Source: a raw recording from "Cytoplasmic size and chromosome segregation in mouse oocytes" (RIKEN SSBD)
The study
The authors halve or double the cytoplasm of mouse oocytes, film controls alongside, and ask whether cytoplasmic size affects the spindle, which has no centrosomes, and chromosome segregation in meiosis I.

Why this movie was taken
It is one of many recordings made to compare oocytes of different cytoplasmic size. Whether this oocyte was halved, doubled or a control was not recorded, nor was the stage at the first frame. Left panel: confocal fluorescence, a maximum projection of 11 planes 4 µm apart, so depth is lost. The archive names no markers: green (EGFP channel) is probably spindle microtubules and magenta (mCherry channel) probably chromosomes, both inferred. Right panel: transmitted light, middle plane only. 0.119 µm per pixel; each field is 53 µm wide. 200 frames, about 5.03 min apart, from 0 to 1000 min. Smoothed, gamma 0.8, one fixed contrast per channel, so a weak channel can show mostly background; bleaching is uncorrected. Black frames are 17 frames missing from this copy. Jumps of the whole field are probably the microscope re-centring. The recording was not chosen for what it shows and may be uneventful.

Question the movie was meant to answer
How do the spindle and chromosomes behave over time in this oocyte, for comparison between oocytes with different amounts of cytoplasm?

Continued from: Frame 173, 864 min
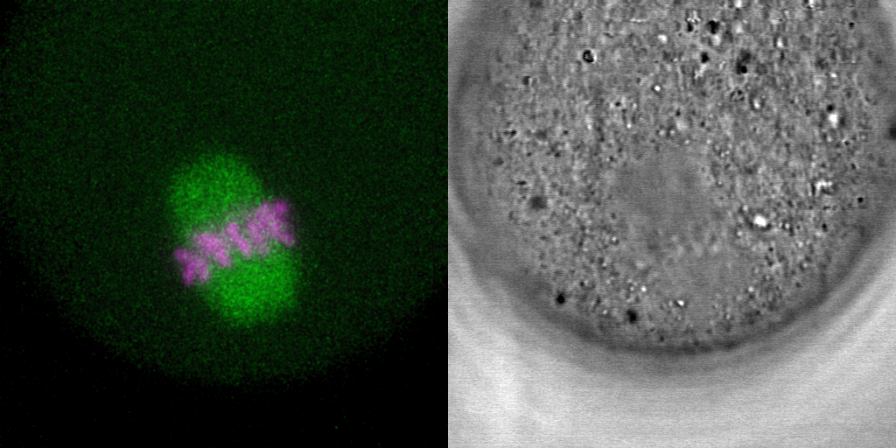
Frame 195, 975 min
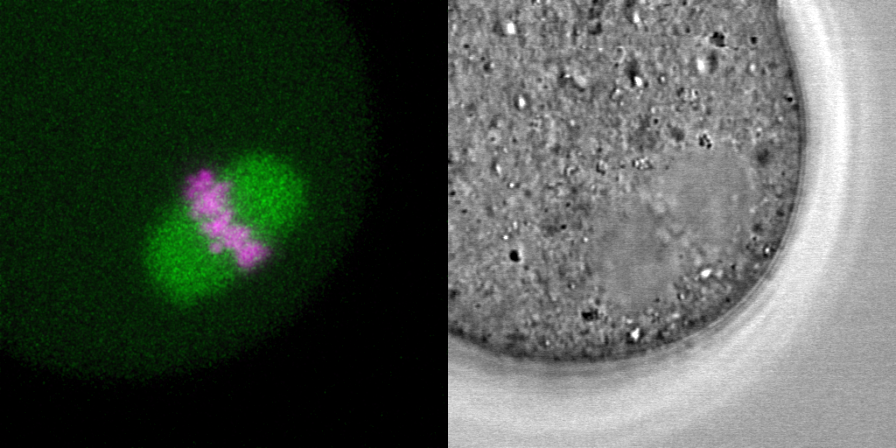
The egg still holds its metaphase II arrest, about nine hours after anaphase I, with the best-ordered plate so far. At 884 min its dyads spread over about 10 µm, with a gap between two rough rows, while the spindle appears to shorten from about 22 to 17 µm. Both changes reverse together: by 975 min one band about 4 µm thick crosses a spindle about 22 µm long. This argues against anaphase II and fits a tilted spindle exposing the plate partly face-on. Tilt therefore probably explains more of the earlier scatter, including that at 849 min, than I allowed; some attachment correction may still occur.

The spindle axis turns substantially as the surrounding organelles rearrange, so the whole egg probably rolled. The spindle now lies roughly parallel to the nearest visible cortex, both poles about 5–7 µm from it. This resembles the parallel cortical placement known from other mouse eggs, although the pole pointing outward at 864 min could have been largely a matter of viewing angle. Active anchoring cannot be shown.

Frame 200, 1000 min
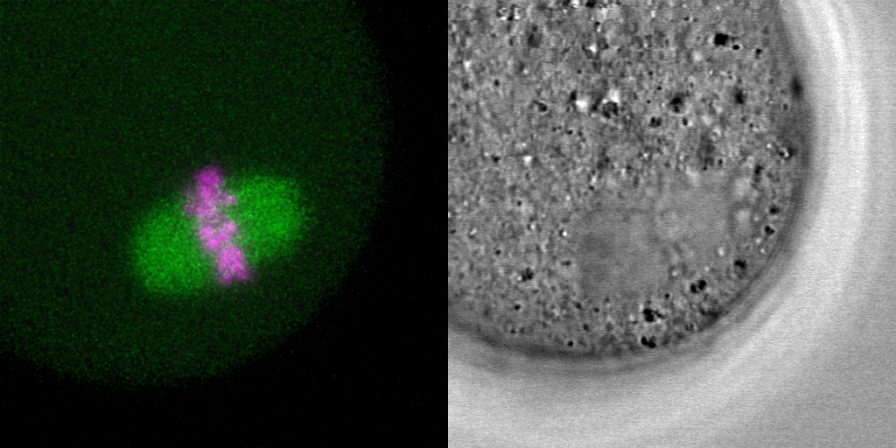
The egg holds its metaphase II arrest to the end of the recording, almost ten hours after anaphase I. Its dyads stay in one band about 4 µm thick, most even at 985–990 min and slightly rougher by 1000 min, when a few bodies sit just off one face. That is probably small oscillation or a slight change in view, and sister chromatids do not separate. The spindle remains bipolar and about 21–22 µm long, with its broad caps intact. Constant length means microtubule growth, sliding and loss are probably balanced, while Emi2 is the likely brake on APC/C.

The spindle axis turns about 30° by 985 min, then partly back. It ends tilted to the visible cortex, one pole about 6 µm away and the other about 10 µm, so the parallel placement at 975 min was not stable. Rolling of the egg, or rotation of a loosely held spindle, could explain this; the cortex blurs too, so the plane also shifted.

Whether the egg was originally halved remains unresolved.

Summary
A mouse oocyte has no centrosomes, so microtubules from MTOCs and around chromatin organise into a spindle that separates homologues and then holds sister chromatids for fertilisation. Labels here are inferred. This oocyte lost its germinal vesicle between 10 and 15 min, and microtubules filled the chromatin region by 35–40 min. Individual bivalents, many at the edge of a microtubule mass, were distinct by 80 min. The spindle elongated to about 30 µm by 121 min, and a plate gathered by 206 min, but bodies kept leaving it until 397 min. Meanwhile the spindle appears to have moved in depth toward the upper or lower cortex, hidden by the projection. Homologues separated between 407 and 412 min, about 6.6 hours after envelope breakdown, with one chromosome briefly lagging. The surface bulged over a flat-lying spindle, and cytokinesis produced a large polar body, about 28–30 µm across at 462 min. The egg assembled a new microtubule mass by 503–513 min without visibly reforming a nucleus. It was bipolar by 598 min, then held metaphase II beneath the cortex, with no sister separation, to 1000 min.

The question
The movie answers this partly. It clearly shows one oocyte's sequence: assembly and congression (80–206 min), a spindle about 25–27 µm long with unsettled alignment (206–397 min), anaphase with a transient laggard that rejoined its set (412–432 min), and a 20–22 µm meiosis II spindle (638–1000 min). The two chromosome sets carried similar signal, but chromosomes cannot be counted, so accurate segregation is unproven. The cell stayed about 60 µm wide; the egg (57–58 µm) and polar body (28–30 µm) together match that volume. Two other recordings of the set, also of unknown treatment, show cells about 60 and 70 µm wide that entered anaphase about 8 hours after envelope breakdown, later than this one. A 60-µm cell is compatible with halving, but the treatment is unrecorded, so the effect of size is not answered.

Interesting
1. The spindle lay nearly parallel to a nearby cortex, and at 417 min both chromosome sets sat in surface bulges with a furrow over the midzone. In other mouse oocytes, such non-perpendicular cortical spindles furrow only the nearer membrane, and division stays asymmetric if one pole drives a protrusion (PMC6168559). The bulges are clear; spindle depth is inferred from focus. The polar body took about a tenth of the volume. Another recording with a cortical spindle in a 60-µm cell gave one about 28 µm wide, so a central spindle is not needed to explain its size. Test: film spindle angle and depth in 3D in halved and control oocytes, with and without actin perturbation.

2. Polar-body chromatin loosened among microtubules by 513 min, after the egg's set, then formed a changing array (528–538 min). In the other recording a polar body of similar size also carried chromosomes on a microtubule mass. Enough inherited cytoplasm might support spindle assembly. Confidence is moderate, as this polar body later left view. Test: compare polar bodies of different sizes, using tubulin, kinetochore and Cdk1 reporters.

3. The meiosis II spindle stayed shorter than its predecessor although the egg kept about 90% of the cytoplasm. Halved chromosome content or changed regulators may limit length. The difference is fairly clear, though tilt matters. Test: measure both spindles in 3D, varying cytoplasm and chromatin separately.

